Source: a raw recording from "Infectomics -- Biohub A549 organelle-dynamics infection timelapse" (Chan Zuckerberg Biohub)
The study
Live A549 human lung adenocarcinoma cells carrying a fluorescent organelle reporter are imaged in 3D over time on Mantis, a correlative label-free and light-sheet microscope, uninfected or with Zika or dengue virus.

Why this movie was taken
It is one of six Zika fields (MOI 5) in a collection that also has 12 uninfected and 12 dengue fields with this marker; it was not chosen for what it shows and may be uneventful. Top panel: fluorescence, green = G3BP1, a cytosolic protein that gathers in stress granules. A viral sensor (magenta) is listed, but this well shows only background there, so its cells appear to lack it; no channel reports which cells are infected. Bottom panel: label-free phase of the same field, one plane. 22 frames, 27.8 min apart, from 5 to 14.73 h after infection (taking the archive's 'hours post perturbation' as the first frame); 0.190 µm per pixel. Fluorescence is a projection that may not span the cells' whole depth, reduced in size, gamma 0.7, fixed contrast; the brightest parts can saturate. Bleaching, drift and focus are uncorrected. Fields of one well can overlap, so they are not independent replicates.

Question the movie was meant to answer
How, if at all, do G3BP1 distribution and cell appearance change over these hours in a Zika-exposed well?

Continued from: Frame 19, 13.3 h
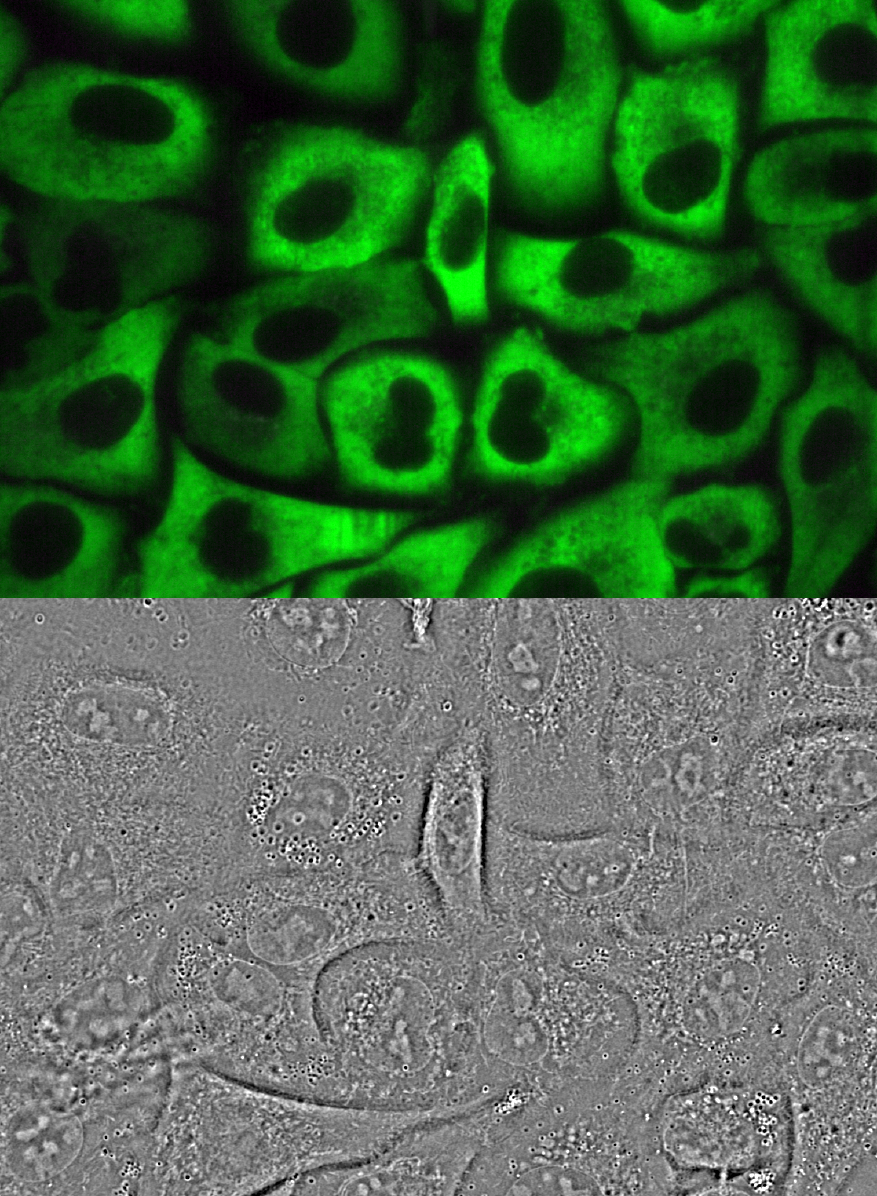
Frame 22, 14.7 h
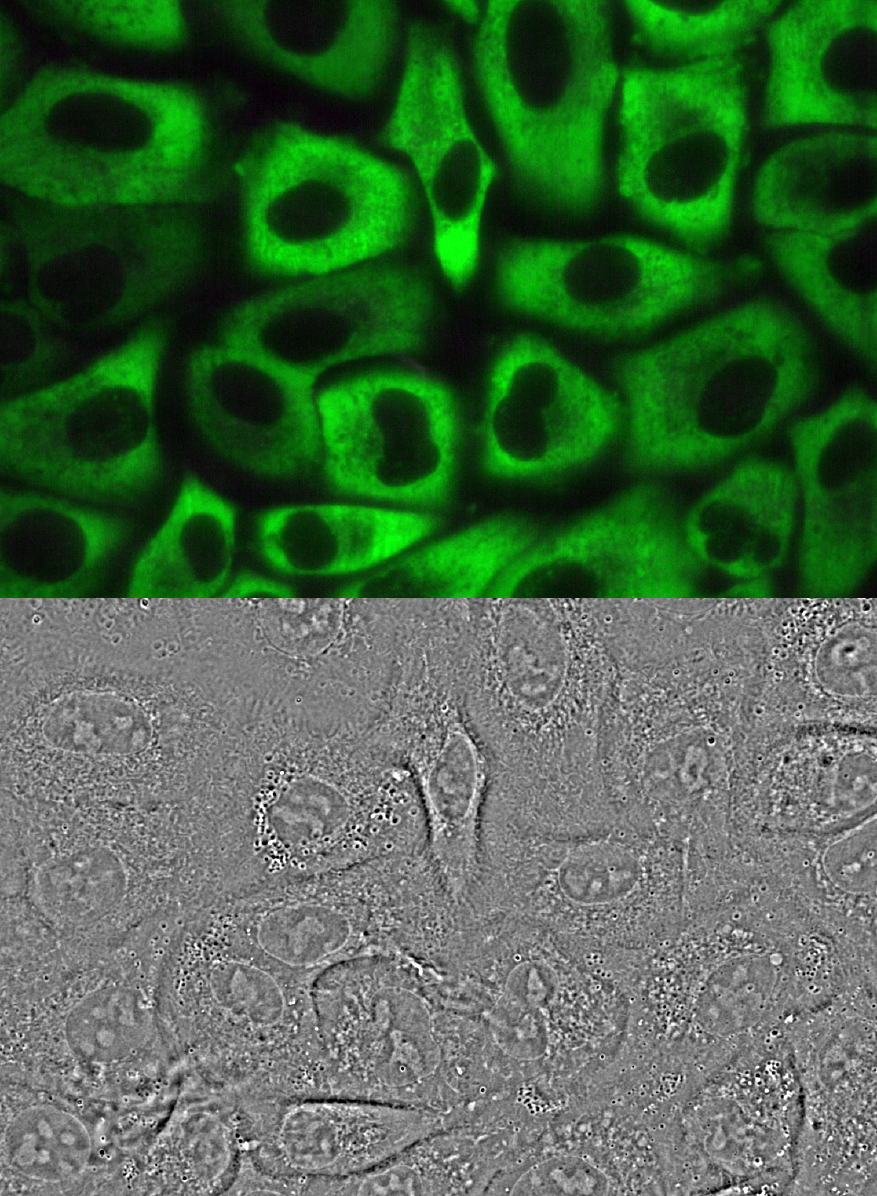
A sixth cell, the long one at the lower left, has divided. It was spread with a G3BP1-free nucleus at 13.3 h; by 13.8 h it had drawn into a steep-edged body filled with G3BP1 except for a thin bar, probably the metaphase plate. Two daughters followed at 14.3 h, already excluding G3BP1 from re-forming nuclei, which are larger and clearer at 14.7 h. Beside the right daughter's nucleus a G3BP1-poor patch coincides with a cluster of granules in phase, which supports an organelle-rich zone in this case.

The arched cell's narrow daughter has pushed a broad sheet upward within the last 28 minutes, while G3BP1 stays concentrated in its thick opposite end. Its narrowness was therefore a delay, not a lasting failure to adhere.

In the fifth division's daughter, the dark patch has become part of a multilobed G3BP1-free profile. That favours an extra nuclear lobe there over an organelle-rich zone. Uneven chromosome segregation could cause it, but the mother's nucleus was already two-lobed, so lobing may simply recur in this lineage.

G3BP1 remains diffuse to the end, without a stress granule response. The cells may be uninfected, at an early stage or suppressing assembly; this movie cannot distinguish these.

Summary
These A549 cells keep G3BP1 dispersed in the cytosol while they grow, move and divide. From other work, G3BP1 would condense into stress granules if translation initiation stalled, but no such response appears from 5.0 to 14.7 h. The visible redistributions of G3BP1 mostly follow mitosis. When a cell rounds and its nuclear envelope breaks down, G3BP1 enters the former nuclear area, sometimes leaving a bar where chromosomes probably lie, and new nuclei then exclude it again.

Six divisions finish: sisters already rounded at 5.0 h re-spread by 5.9 h, and daughters of five more cells appear by 8.2, 9.2, 10.6, 13.3 and 14.3 h. A seventh, mostly outside the field, probably occurs around 11.9 to 12.4 h. Retraction fibres mark several mother cells' former footprints, and most daughters visibly flatten within about an hour of separating. One daughter of the arched cell stays narrow until about 14.3 h, then extends a broad sheet. Cells also close the bare gap seen at 5.0 h, so adhesion, motility and division all remain functional.

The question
The movie answers this partly. G3BP1 stays diffuse in interphase cells throughout (5.0, 7.3, 9.6, 12.4 and 14.7 h). Its clear changes accompany division, such as filling the angular cell at 7.3 h. The few specks in the bright pair neither multiply nor spread. Cell appearance changes through mitosis, re-spreading and migration, with no obvious death or cytopathic effect. An uninfected field of the same experiment looks alike: diffuse G3BP1, divisions, lobed nuclei and isolated specks beside them. In another field of this Zika well, one small blebbing cell gathers bright foci, so larger foci would be visible here; what they are, and whether that cell is infected, is unknown.

The movie cannot say whether Zika causes or prevents any of this. Infected cells are not identified, and granules that form and dissolve between frames, or outside the projected depth, would be missed. Their absence would be unsurprising even with infection, since only about 10% of infected Huh7 liver cells held TIA-1-containing granules in one study [PMC6613768].

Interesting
1. The bright pair keeps lobed nuclei and does not divide. G3BP1 specks, and later vesicles with reduced G3BP1, occupy the indentations. This could reflect earlier faulty mitosis or a centrosomal organelle cluster. Similar nuclei with juxtanuclear specks in the uninfected field argue against a viral replication zone as their general cause. The lobing is clear, its cause uncertain. Staining for pericentrin and ER, with dsRNA to mark infected cells, could test this.

2. Daughters of most divisions, like those in the uninfected field, show a dim patch beside the new nucleus. Such patches usually fade, and one at 14.7 h coincides with clustered granules, favouring organelle-rich zones. The fifth division's darker patch instead joins a multilobed nucleus, but its mother's nucleus was already two-lobed, so missegregation need not be invoked. I am moderately confident of this distinction. Live histone, lamin and organelle markers would test it.

3. In the crescent cell left of the arched cell, refractile vesicles lie mostly beside the nucleus at 7.3 h, surround it by 9.6 h and remain around it, unevenly, at 14.7 h. Its nucleus, multilobed when the cell was narrow at 5.0 h, becomes a smooth oval by 8.2 h as it spreads, so some lobing is reversible. The vesicles may be lipid droplets moved on microtubules. The movement is clear, their identity is not. Droplet dye and brief nocodazole treatment, compared with uninfected cells, would help.

